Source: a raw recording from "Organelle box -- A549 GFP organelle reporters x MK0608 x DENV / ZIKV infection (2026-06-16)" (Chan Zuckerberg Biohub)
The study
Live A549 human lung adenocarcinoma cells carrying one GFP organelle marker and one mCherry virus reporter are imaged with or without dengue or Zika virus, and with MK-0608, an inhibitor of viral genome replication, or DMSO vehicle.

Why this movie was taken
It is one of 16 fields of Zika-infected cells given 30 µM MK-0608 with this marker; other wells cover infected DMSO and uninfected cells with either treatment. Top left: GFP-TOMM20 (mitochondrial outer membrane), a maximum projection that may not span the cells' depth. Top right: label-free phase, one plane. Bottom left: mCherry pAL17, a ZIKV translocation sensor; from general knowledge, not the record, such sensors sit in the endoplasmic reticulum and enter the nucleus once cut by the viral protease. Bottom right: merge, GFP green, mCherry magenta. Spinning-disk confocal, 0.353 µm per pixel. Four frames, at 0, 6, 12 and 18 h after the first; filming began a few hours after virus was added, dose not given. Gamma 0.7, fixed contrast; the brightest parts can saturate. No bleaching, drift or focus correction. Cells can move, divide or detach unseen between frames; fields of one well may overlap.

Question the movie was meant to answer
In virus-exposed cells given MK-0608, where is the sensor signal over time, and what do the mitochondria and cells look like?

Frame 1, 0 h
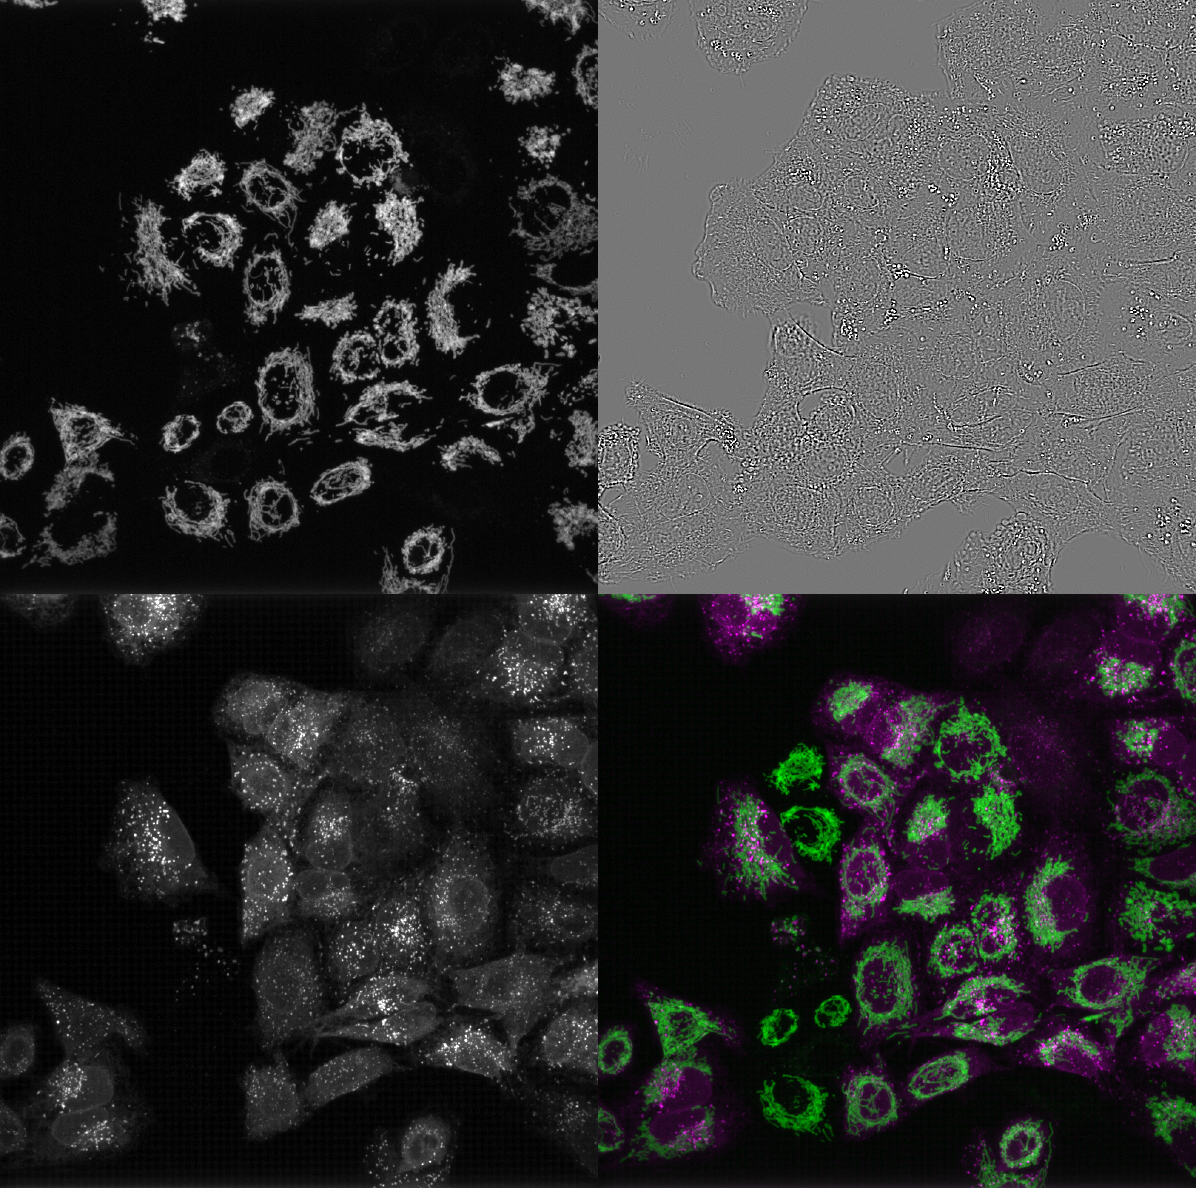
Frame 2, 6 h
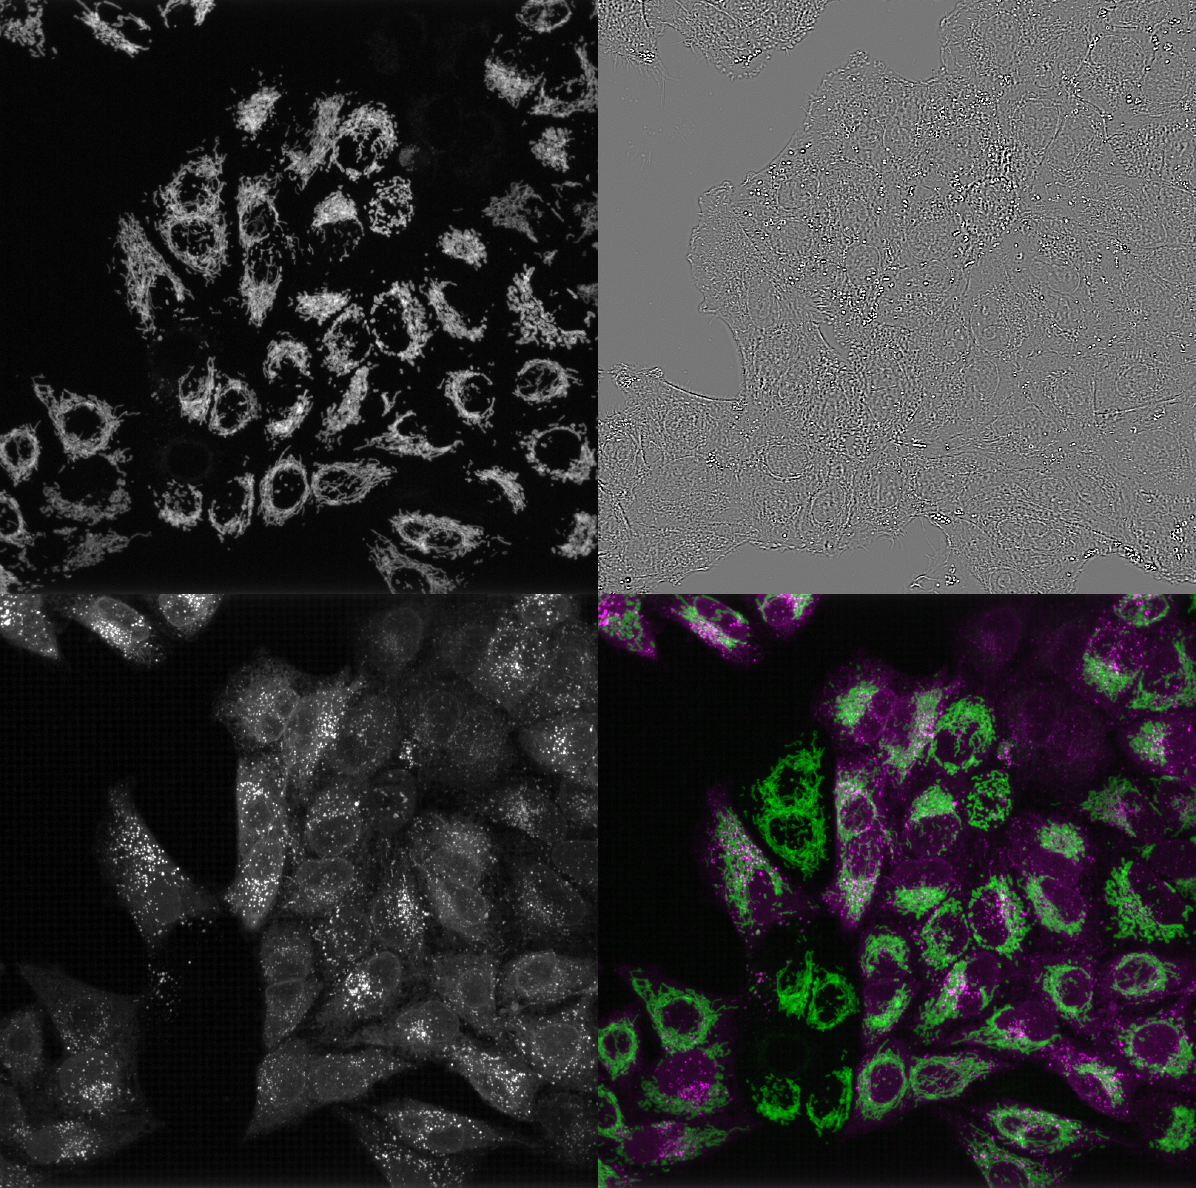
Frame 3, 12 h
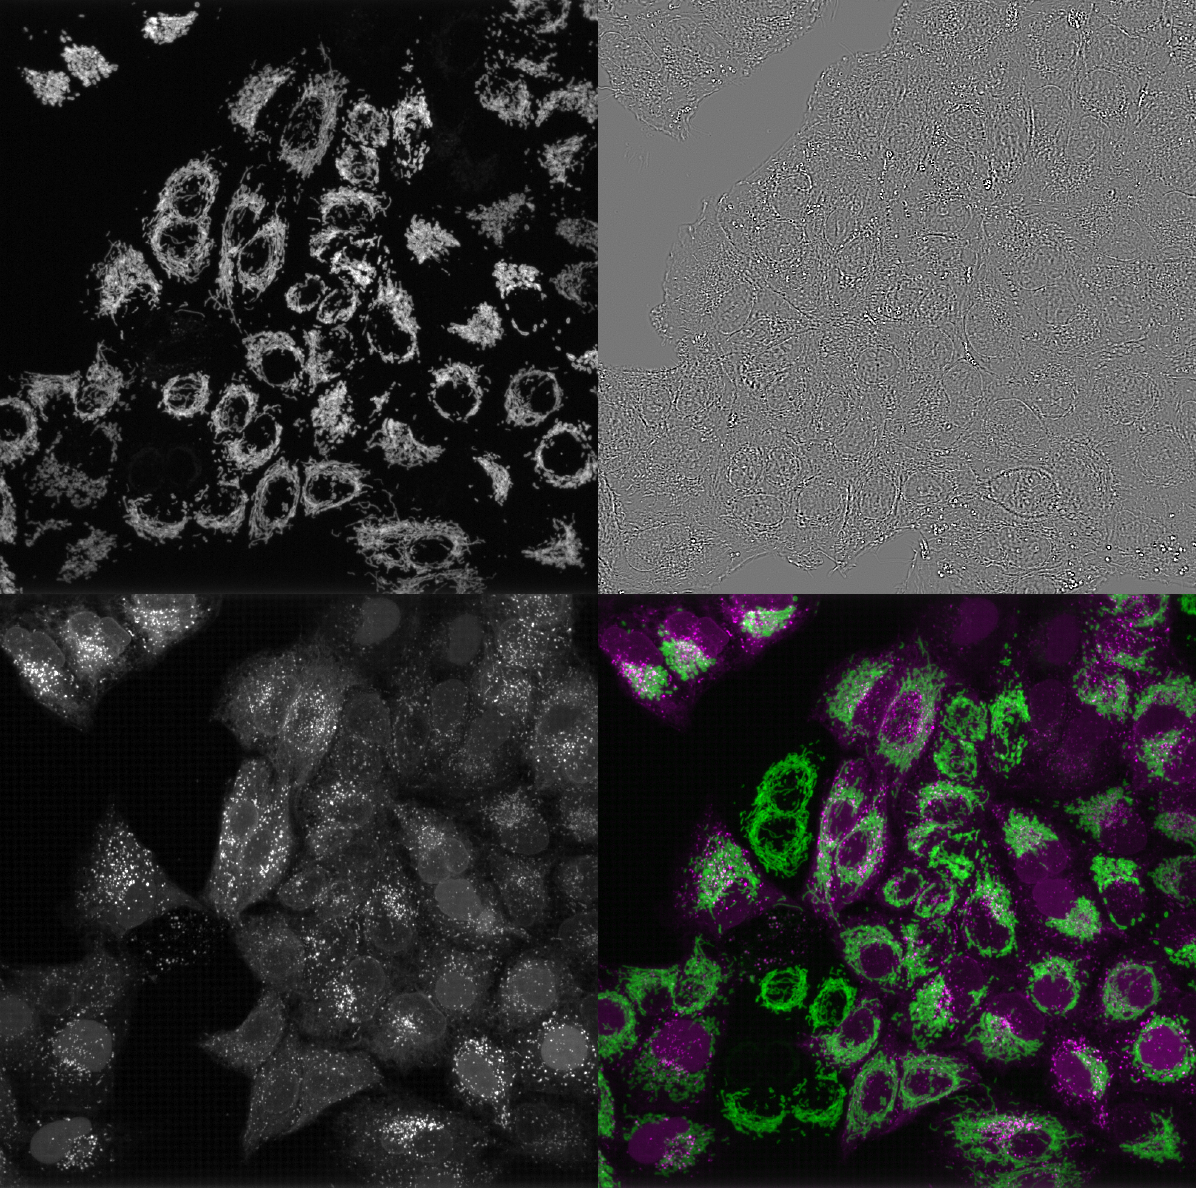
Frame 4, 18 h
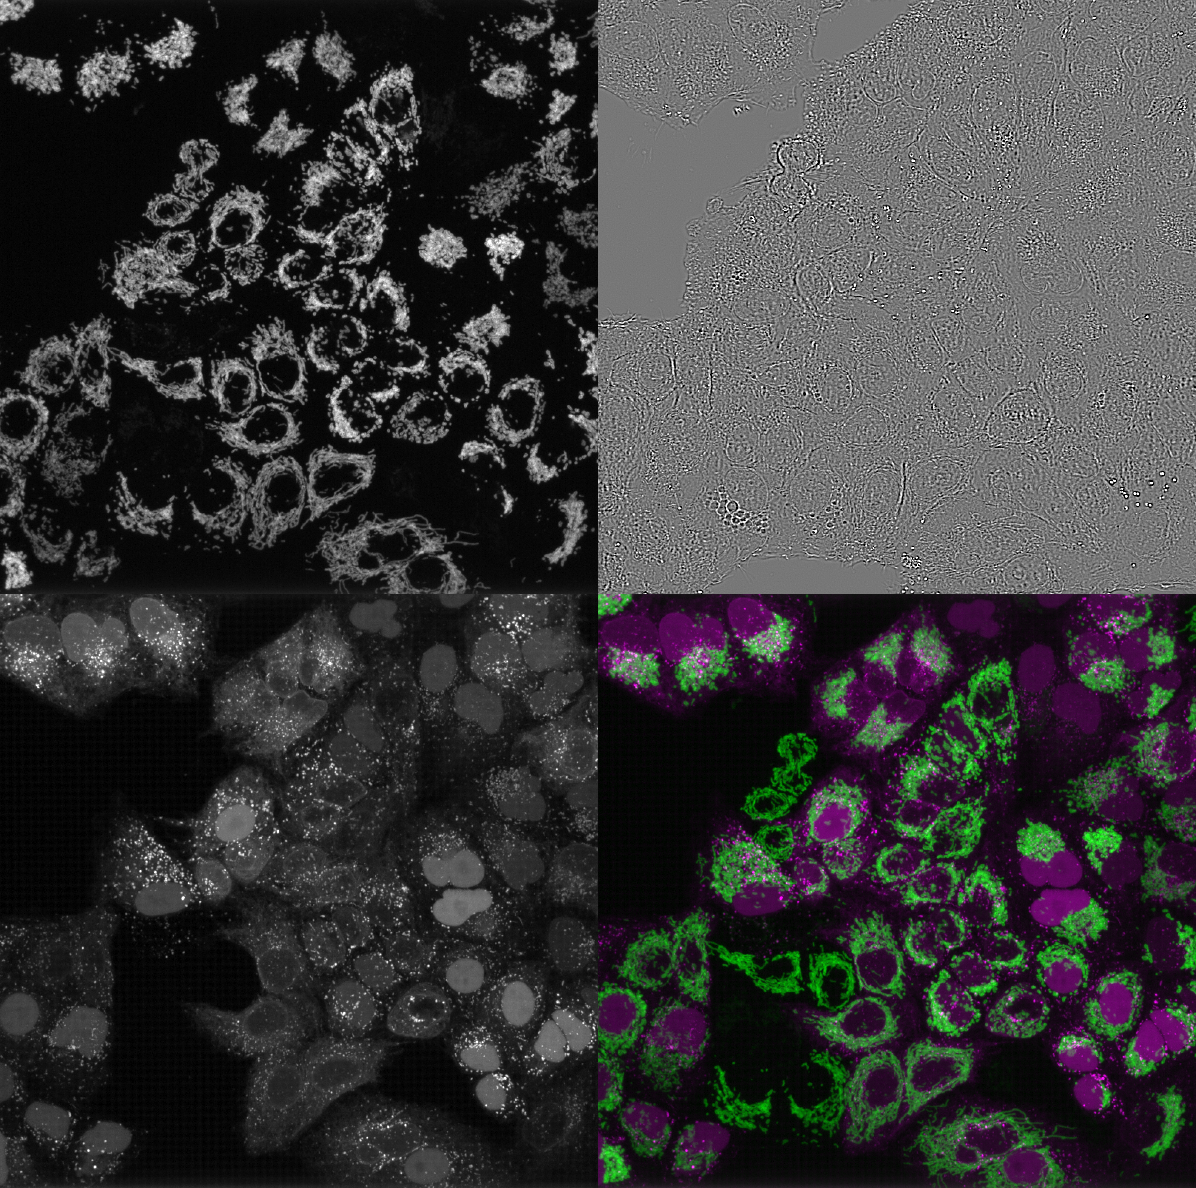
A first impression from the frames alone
Nuclei fill with the protease sensor late despite 30 µM MK-0608. Seen: the sensor stays mainly cytoplasmic at 0 and 6 h, fills about ten nuclei by 12 h and at least two dozen by 18 h, and fades from the diffuse cytoplasm of many of those cells. Established: MK-0608 blocks genome copying, not translation or cleavage, and cleavage is irreversible. Inference: either some genomes are still copied, or protease from incoming genomes slowly accumulates enough cut sensor to show. The notes' comparison fields fit a delay rather than a block. Because the sensor integrates past cleavage, it may overstate ongoing replication in a drug-treated cell.

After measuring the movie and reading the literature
Zika protease sensor reaches nuclei late despite drug
In one field of Zika-exposed lung cells given a drug that should stop the virus copying its genome, a sensor of the viral protease had filled 28 to 31 of 61 scored nuclei by 18 hours of filming; it appeared later and more weakly than in infected cells without the drug, and smooth filling was not found in 68 scored nuclei of uninfected cells.

The tests that would settle the cause (viral RNA, dsRNA, NS3, drug titration, a polymerase-dead genome) are not in these data. What follows is firm on the sensor and open on mechanism.

Zika virus makes its proteins as one chain cut partly by its own protease. The sensor is thought, from general knowledge, to sit at the endoplasmic reticulum until that protease frees it to enter the nucleus. MK-0608 should stop genome copying but not translation of genomes already inside.

In the main field the sensor is cytoplasmic at 0 and 6 h, then fills nuclei. Of hand-placed nuclei, 14/44 had a nuclear/cytoplasmic ratio above 2 at 12 h and 31/61 at 18 h; 28/61 were also smooth inside. Cytoplasm was dimmer around filled than unfilled nuclei (0.045 against 0.066), as expected if sensor had moved, but no cell was tracked.

The check that went against me: in uninfected DMSO cells 7/34 seeds also passed the ratio. These lay on granular cytoplasm, puncta or rounded cells, not filled nuclei. Requiring smoothness, a criterion chosen after this, gave 0/34 there and 0/34 in uninfected drug cells, against 28/61 and 35/54 in the two drug-treated infected fields. Projection of cytoplasm over nuclei can therefore raise the ratio, but did not make smooth filling.

Vehicle cells filled sooner: 43/52 by 12 h, against 14/44 and 11/38 with drug, and median ratios at 18 h were 5.6 and 6.0 against 2.1 and 2.7. With smoothness the 18 h gap narrows, 40/54 vehicle against 35/54 in one drug field. A lag of at least about one frame fits. Each condition is one well, the drug fields may overlap, and dose and drug timing are unrecorded, so a drug effect is likely but provisional.

Residual copying is my favoured contributor: in Vero cells the same compound had an EC50 of 9.6 µM by yield and cut RNA only 1.7 log10 at 22 µM, though antigen was almost gone at 11 µM. Protease from incoming genomes alone would also give a late, weak, accumulating signal. Lobed nuclei seen with drug cannot decide, since compartments reportedly form without NS5 activity.

The nearest paper opened, PMC5850402, already shows such a reporter entering A549 nuclei by about 10 h of Zika infection; PMC4862633 shows partial inhibition by this drug. What is left is the combination, which my limited search did not find in print. It is expected behaviour for an accumulating cleavage sensor, useful mainly as a caution: a filled nucleus does not prove ongoing replication.

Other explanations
1. Protease from incoming genomes only, copying fully blocked: about 0.25. For: the drug does not block translation, cleaved product accumulates, signal is lower and later. Against: nothing here excludes it; it likely needs a high dose, which is not recorded. Lobed nuclei in drug field D5_9 look like vehicle but were not scored and cannot decide, since PMC10754076 cites evidence that ZIKV compartments form without NS5 activity.
2. Drug added late or activated slowly, so copying had begun: about 0.15 as main cause, overlapping residual copying. For: PMC4862633 puts RNA onset at 10-12 h and loss of potency when added later. Against: lag relative to vehicle; addition time unknown.
3. The delay is a well difference in dose or sensor level, not a drug effect: about 0.2, separate from what causes filling. One well per arm; the two drug fields differ (51% and 74% by ratio, 46% and 65% with smoothness).
4. Drug toxicity or nuclear leak: under 0.03. Uninfected drug 0/34.
5. Display, focus or projection: under 0.03. The record calls only GFP a maximum projection; how the sensor panel was made is not stated. Projecting bright cytoplasm over a nucleus did produce raised ratios in uninfected DMSO (7/34), but not smooth filled nuclei (0/34). Averaging is not involved; unseen movement between 6 h frames prevents tracking.

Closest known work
Nearest: PMC5850402 (opened, passages): ZIKV protease reporter in A549 cells. Same: cell line, virus-dependent move from cytoplasm to nucleus, first seen by 10 h, rising to 28 h. Differs: no nucleoside inhibitor in the passages read.
PMC4862633 (opened, passages): the same compound (7DMA) against ZIKV. Same: incomplete, dose-dependent inhibition; RNA onset at 10-12 h. Differs: Vero cells, RNA, antigen and plaques, no protease sensor.
PMC9640912 (opened, passages): ER-anchored reporter, nuclear from about 8 h in DENV. Differs: no replication inhibitor in the passages read.
PMC10754076 (opened, passages): perinuclear ZIKV replication compartments; cites formation without NS5 activity. Differs: no sensor or this drug in the passages read.
PMC5697845 (not opened, abstract only): DENV NS3-activated nuclear Cre sensor.
Left as new: only the combination, this sensor type with this drug over time in A549 cells.

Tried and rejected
Ratio >2 alone was rejected as specific after uninfected DMSO gave 7/34; smoothness added afterwards gave 0/34 but was applied only to 18 h and to five of six fields. The uncut detector was rejected for false outlines; strict cuts undercount lobed and dim nuclei. My earlier statement that the uninfected controls were zero rested on the strict detector and B5_3 only. Nuclear lobing was dropped as a test of copying. Mitochondria were viewed, not measured. Seeds were placed by eye, unblinded; some in the uninfected field missed nuclei. D5_13, D5_8, C5_6 and B5_1 were not opened (five-movie limit).

